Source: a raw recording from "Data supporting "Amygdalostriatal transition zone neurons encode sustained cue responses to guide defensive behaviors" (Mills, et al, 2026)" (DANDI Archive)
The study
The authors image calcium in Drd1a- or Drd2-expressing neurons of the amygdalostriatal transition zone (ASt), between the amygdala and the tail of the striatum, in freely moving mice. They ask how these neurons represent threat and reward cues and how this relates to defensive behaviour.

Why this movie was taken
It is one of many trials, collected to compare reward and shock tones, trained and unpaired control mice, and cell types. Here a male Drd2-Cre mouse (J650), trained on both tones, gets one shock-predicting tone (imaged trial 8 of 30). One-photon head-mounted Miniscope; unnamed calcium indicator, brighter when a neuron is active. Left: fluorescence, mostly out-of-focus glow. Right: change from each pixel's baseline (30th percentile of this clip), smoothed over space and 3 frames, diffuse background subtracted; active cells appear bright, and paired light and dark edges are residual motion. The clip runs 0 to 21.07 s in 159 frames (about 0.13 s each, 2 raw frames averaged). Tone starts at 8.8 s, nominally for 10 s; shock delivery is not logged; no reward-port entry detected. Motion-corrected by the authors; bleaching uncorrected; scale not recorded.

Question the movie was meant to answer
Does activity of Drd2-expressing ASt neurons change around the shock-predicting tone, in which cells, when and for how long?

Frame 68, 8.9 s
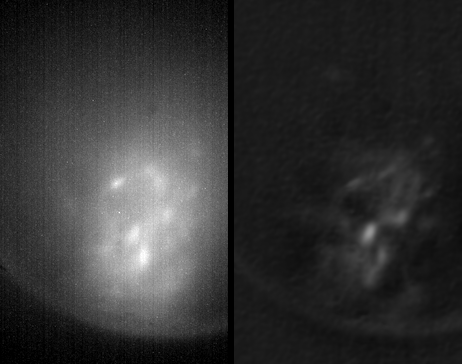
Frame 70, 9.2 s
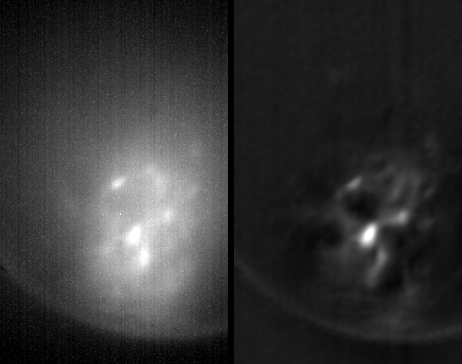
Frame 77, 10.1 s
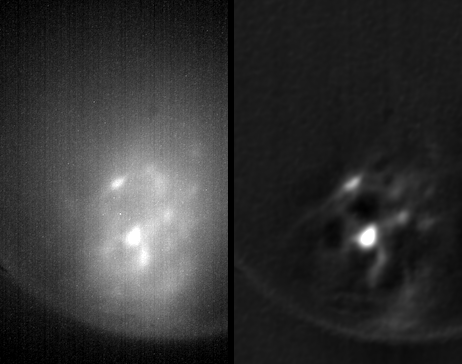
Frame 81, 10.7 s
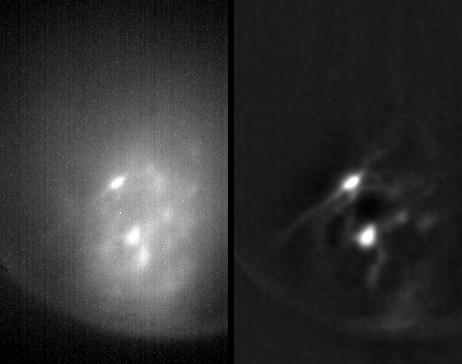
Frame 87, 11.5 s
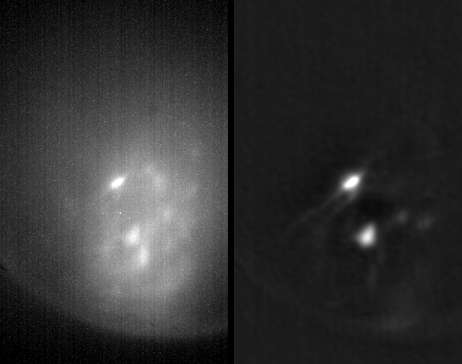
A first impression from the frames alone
The upper neuron's processes become clear only with its second calcium step and fade before its soma. Seen: at 9.2-9.6 s the soma is clearly raised but has at most a faint streak. During the second rise (10.1-10.8 s) a long process, a side branch and an extension from the opposite pole become sharp. They weaken by 11.5 s and are nearly gone by 12.5 s, while the soma stays bright. Known: back-propagating spikes and local regenerative events can open dendritic calcium channels, and thin processes clear calcium quickly. Inference: the second step may be a different event from the first, such as a high-frequency burst or a dendritic plateau that invades the arbor, rather than more of the same firing. The plain alternative is a visibility threshold: a process at a fixed fraction of somatic signal shows only when the soma is very bright. The processes could also be axonal, or be revealed by a focus change.

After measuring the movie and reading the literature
Neuron's branches light up early, then dim first
In one neuron on one trial, fine branches that seem to light up only late in the response to a shock-predicting tone were already faintly active in its first stage, and they went dark within about three seconds of the peak while the cell body stayed bright.

Two missing facts limit this: the result is one neuron on one trial, and it could not be repeated, because none of five other movies resolves a process and other trials of this mouse were unavailable. A test for a stronger second step also came out against my first reading.

A Drd2-expressing neuron of the amygdalostriatal transition zone answered a shock-predicting tone in two steps. The first reader saw its processes sharpen only at the second step and fade before the soma, and suggested a different event, such as a burst or dendritic plateau.

The process is real in both panels. It was not silent in the first step. Averaging frames 70-76 after registration reveals it along its length, at 0.37 of its peak-window level (0.30-0.44). The soma's fraction was 0.39-0.50 over 36 measurement choices, and the paired difference was -0.01 (-0.11 to 0.07). Of 400 overlapping control lines, 3 matched the mean process signal in step 1 and none at the peak. The process looked absent because it was faint and diffuse glow was highest then.

The early fade is clear in all three segments and the branch. The process decayed in about 0.9 s, the soma in about 8 s; when the process was at baseline the soma was still at 0.64. A visibility threshold cannot explain this, and focus or motion is unlikely.

Why step 2 looks stronger is open. Matching raw fractions suggest the same kind of event. But a process that clears faster should retain less of step 1, so matching fractions imply a greater gain at step 2. Every one of 32 fits gave a ratio above 1, from 1.07 to 2.90, and a single-gain model overpredicted step 1 (0.71 vs 0.56). Indicator nonlinearity, soma clipping and glow could each do this without a new event; so could a burst or plateau, and step 2 overlapped a dart. I favour the ordinary account at about 70% and give a distinct event about 18%. Cause of the fade, continued somatic firing, and the process's identity are untested.

Slower somatic than dendritic kinetics with coupled amplitudes is known in cortical neurons (PMC6974354), with a similar kernel model in PMC6821494. The parts of the source paper that I read do not discuss processes. What remains new is one example in this cell type.

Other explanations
1. Step 2 is a different event (burst invasion or dendritic plateau): about 18%. For: gain ratio above 1 in 32 of 32 fits; step 2 overlaps a dart (457 px/s in the bin near 9.5-10.5 s). Against: the process already responds in step 1; raw process and soma fractions agree; no consistent distance trend in raw fractions (0.32, 0.43, 0.41), and the gain ratio is largest proximally in most fits, where soma glare and glow are worst.
2. Fixed process-to-soma ratio plus a visibility threshold throughout: excluded for the fade, since the process is ~0 while the soma is at 0.64, above its step-1 level. Adequate for the raw rise.
3. Soma kept bright by continued firing that does not fill the process: about 10%, not separable from slow somatic clearance. A nearby spot decays with tau 1.56 s and the lower bright cell at about 11-15 s, so decay differs between cells. The upper cell has the highest resting excess of three (17.4 vs 8.7 and 5.7 raw), compatible with heavy indicator loading but no proof.
4. Focus or motion: about 2%. Static contrast changes by a few percent and shift is about 1 px; before the tone, movement included, the process stays at -0.04 to 0.07 of peak.

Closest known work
PMC6974354 (Francioni 2019; opened at passages), nearest: GCaMP6s two-photon in V1 layer 5. Calcium events rise and decay more slowly in soma than dendrites, with highly correlated peak amplitudes; it also reports that high-frequency bursts couple soma and dendrites better than low-frequency spikes. Same: coupled amplitude, faster decay away from the soma. Differs: cortical cells with identified dendrites. What is left as new: the same pattern in one Drd2+ ASt neuron seen with a one-photon miniscope.
PMC6821494 (Kerlin 2019; opened at passages): fits each dendritic segment with its own amplitude and decay applied to the deconvolved soma or trunk; same model type. Motor cortex.
PMC4166350 (Oikonomou 2014; opened at passages): dendritic plateaus in spiny neurons of striatum and amygdala in vitro. Makes the rival possible, not shown here.
PMC13475495 (CA3 dendritic calcium spikes; abstract only): not opened.

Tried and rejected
- Unregistered profiles gave step-1 fractions of 0.57 (proximal, mid) and 0.92 (opposite extension); replaced after registration and path recentring. Before recentring, the registered z was only 1.0-5.1.
- z of 8-24 dropped as the main evidence in favour of the 400 control lines. Of the 8 earlier control lines, two were about 0.2 at one or both times.
- First shared-drive fit on all frames (R2 0.83-0.92 vs 0.32-0.45 for scaled soma alone; four soma constants tried) replaced by the held-out fit and two-gain fit.
- Soma width as a focus measure: confounded by the process.
- Lower-cell stalk: peaks at 9.1 s, 0.23 by 11 s, same direction, but lies in bright glow and may be another cell; not counted.
- Half-rise order of process and soma (differences up to about 0.2 s): too near the frame interval to claim.
- Projection or averaging: the process is in the left panel, which has no background subtraction, as well as in the change panel, so subtraction did not create it. My 7-frame averaging makes step 1 visible but also averages glow, hence the control lines. Two raw frames were averaged and the authors motion-corrected before I saw it. Overlap with another cell's process cannot be excluded in one-photon data.

